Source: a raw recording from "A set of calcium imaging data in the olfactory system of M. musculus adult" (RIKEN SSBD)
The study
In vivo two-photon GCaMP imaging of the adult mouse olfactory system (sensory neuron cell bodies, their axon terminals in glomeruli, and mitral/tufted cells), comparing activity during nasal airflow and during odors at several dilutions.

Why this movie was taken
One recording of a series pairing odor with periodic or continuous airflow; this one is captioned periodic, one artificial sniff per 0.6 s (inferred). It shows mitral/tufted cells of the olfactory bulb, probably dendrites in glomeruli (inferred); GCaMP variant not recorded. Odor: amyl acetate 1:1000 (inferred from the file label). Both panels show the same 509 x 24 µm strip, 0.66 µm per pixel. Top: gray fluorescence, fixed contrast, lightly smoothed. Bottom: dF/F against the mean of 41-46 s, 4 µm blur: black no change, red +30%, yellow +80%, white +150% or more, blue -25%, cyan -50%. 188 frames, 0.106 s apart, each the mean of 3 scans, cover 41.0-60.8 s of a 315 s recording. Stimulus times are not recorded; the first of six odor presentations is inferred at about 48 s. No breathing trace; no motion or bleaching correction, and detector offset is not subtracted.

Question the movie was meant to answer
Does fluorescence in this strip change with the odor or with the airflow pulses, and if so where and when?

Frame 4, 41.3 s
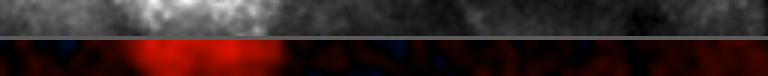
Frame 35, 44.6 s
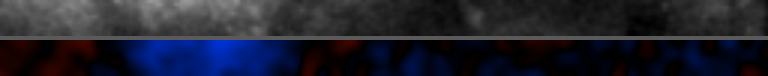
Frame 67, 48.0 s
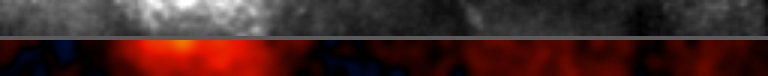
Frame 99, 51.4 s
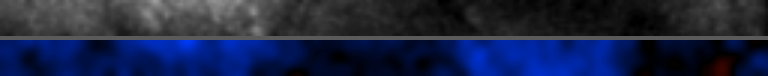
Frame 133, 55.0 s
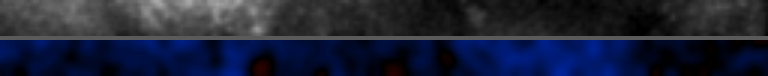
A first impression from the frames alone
Glomeruli appear to change firing order between airflow and odor. In the airflow rhythm the larger glomerulus leads, the dim glomerulus follows by about 0.045 s and the end territory by about 0.07 s (averaged values from the notes). In the large response the notes give the opposite order: the end territory and dim glomerulus rise first, and the larger glomerulus about 0.1 s later. A fixed lag from scanning, indicator or axon conduction would keep one order for both stimuli. In the kymograph the larger glomerulus's two strong bursts fall at about 49.1 and 49.75 s, close to where its preceding 0.6 s rhythm (about 47.9, 48.55 s) predicts. It may therefore be an amplified airflow burst, while the others respond to odor arrival itself. This is inference: one presentation, with an offset of about one frame.

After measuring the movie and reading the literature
Odor reorders which bulb glomeruli light up first
In one strip of one mouse's smell center, one patch that lights up just after a bright neighbor with each puff of air lights up just before it when an odor comes with the air, while the second patch named in the original note mostly stays behind.

Three tests this claim needs could not be run: unaveraged scans, the other five presentations, and a record of odor arrival. What follows is one strip and two odor presentations, four odor cycles in all.

Mitral/tufted cell glomeruli follow each artificial sniff, and the question is whether odor changes their order. For one of the two named pairs it does. In airflow the dim glomerulus rises after the large bright one in 24 of 24 cycles, by 0.038 s on average. With odor it rises before it in 4 of 4 cycles: 0.037 and 0.064 s ahead here, 0.044 and 0.121 s ahead in the continuous-airflow companion. At frame 76 it is already up 161% while the bright glomerulus is at baseline.

The averaging of three scans is a fair worry, since most of these leads are shorter than a frame. Simulated recordings with the airflow order kept, the same frame averaging and a linear to cubic indicator never gave the observed reversal. The simulation assumes that both glomeruli share kinetics. The lead also depends somewhat on the measure: in the first cycle it falls to 0.009 s at 80% of the rise and to 0.026 s after subtracting the airflow cycle.

The other named pair fails. The left end territory looks early only because the bright glomerulus starts from an airflow trough. By half-rise it leads in 1 of 4 odor cycles, by 0.008 s, and trails in 3.

A swap that was not listed may be larger. The right end is near the front in airflow but last in 2 of 2 first odor cycles, by 0.126 and 0.158 s. Its second cycles do not help: one measures early, by 0.084 s, and one cannot be measured, because its signal stays on a plateau.

The bright glomerulus is not merely showing an amplified airflow burst. It rises within 0.04 s of the time its rhythm predicts, but in the companion, without a clear rhythm, it rises by 106% at the same moment.

What is seen is the change of order. A fixed delay does not explain it. The cause, such as receptor sensitivity, odor transport or bulb circuit, is untested.

The result is expected. The nearest paper I opened, PMC7378796, reports odor advancing putative mitral-cell spikes by about 60 ms, and glomerulus-specific odor latencies are in print. What remains is one example of a rank swap. The probable source, Iwata et al. 2017, has 'mechanosensory-based phase coding' in its title; I could not open it, and from memory odor-driven phase shift is its main claim.

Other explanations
1) B shows only an amplified airflow burst (the reader's version): about 0.07. For: half-rise 48.975 s, near the predicted 49.013 s (pre-odor residual SD 0.004 s; later cycles up to 0.018 s early). Against: B rises 106% at the same time in the companion, with no clear rhythm in it, and has an odor residual above 4 SD at frame 76.
2) Amplitude or threshold effect: about 0.9 as the cause of L's apparent lead. For D and E about 0.05: in simulations with the true lag unchanged, an odor response much larger in D and a linear to cubic indicator, 1-99% of D-B was +0.007 to +0.090 s (observed -0.037), and of E-B -0.006 to +0.052 s (observed +0.126); no run reached the observed values. The model is simple: shared kinetics, chosen constants; glomerulus-specific kinetics or saturation were not simulated.
3) Averaging three scans, or sampling: the half-rise bias is about 0.01 s SD, up to 0.03 s; included in the a check simulation, which did not reproduce the swap. About 0.04.
4) Odor onset meets an airflow trough in B: subtracting the airflow cycle shrinks D-B to -0.026 s in cycle 1 and leaves -0.066 s in cycle 2; the companion has no clear rhythm in B or D. About 0.1.
5) Scan order, drift or light spill: under 0.03. Lines running along the strip is inferred; regions between D and B stay near baseline at frame 76.
6) Clipping (up to 27% of L pixels): unclipped pixels alone give the same order.

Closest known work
Nearest opened: PMC7378796 (passages read). Odor advances putative mitral-cell spikes from 268.6 to 206.7 ms after inhalation, while putative tufted cells do not shift. Same: odor changes sniff-locked timing by tens of ms, unevenly across cells. Differs: spikes, by cell type, natural breathing, no rank between glomeruli. Left as new against it: one example of a rank swap between glomeruli, which Iwata et al. may already show.
Iwata et al. 2017 (no PMC copy found; not opened): by title and memory the same effect, probably the same dataset.
PMC8059884 (passages read): says sensory input has glomerulus- and odor-specific latencies (citing Spors 2006, Iwata 2017). Differs: glutamate imaging, no airflow comparison in the passages read.
PMC6397951 (passages read): odor onset latencies spread over about 150 ms, set mainly by glomerulus. Differs: juxtaglomerular cells, no airflow comparison in the passages read.
PMC6597857 (passages read): artificial inhalation; clean-air responses too rare to compare latencies.
PMC13116878 (passages read): only a reference to Iwata found.
PMC8691435 (abstract in search only): honey bee, airflow and odor codes superpose; other animal.

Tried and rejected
Second-odor-cycle half-rises first came out NaN because the window ran past the signal's fall; redone with a fixed window (then 15). E's second-cycle value (-0.084 s main) is reported but not used: no trough. Regions S and M were dropped: airflow amplitude 6-9%, lag scatter about 0.05 s. Frame-wise 4 SD onset after airflow subtraction could not rank D, L and B (all frame 76); in the companion it gave D at frame 76, B and L at 77, E at 78. Not runnable: unaveraged scans, the other five presentations, odor arrival time. Searches for the source paper failed.

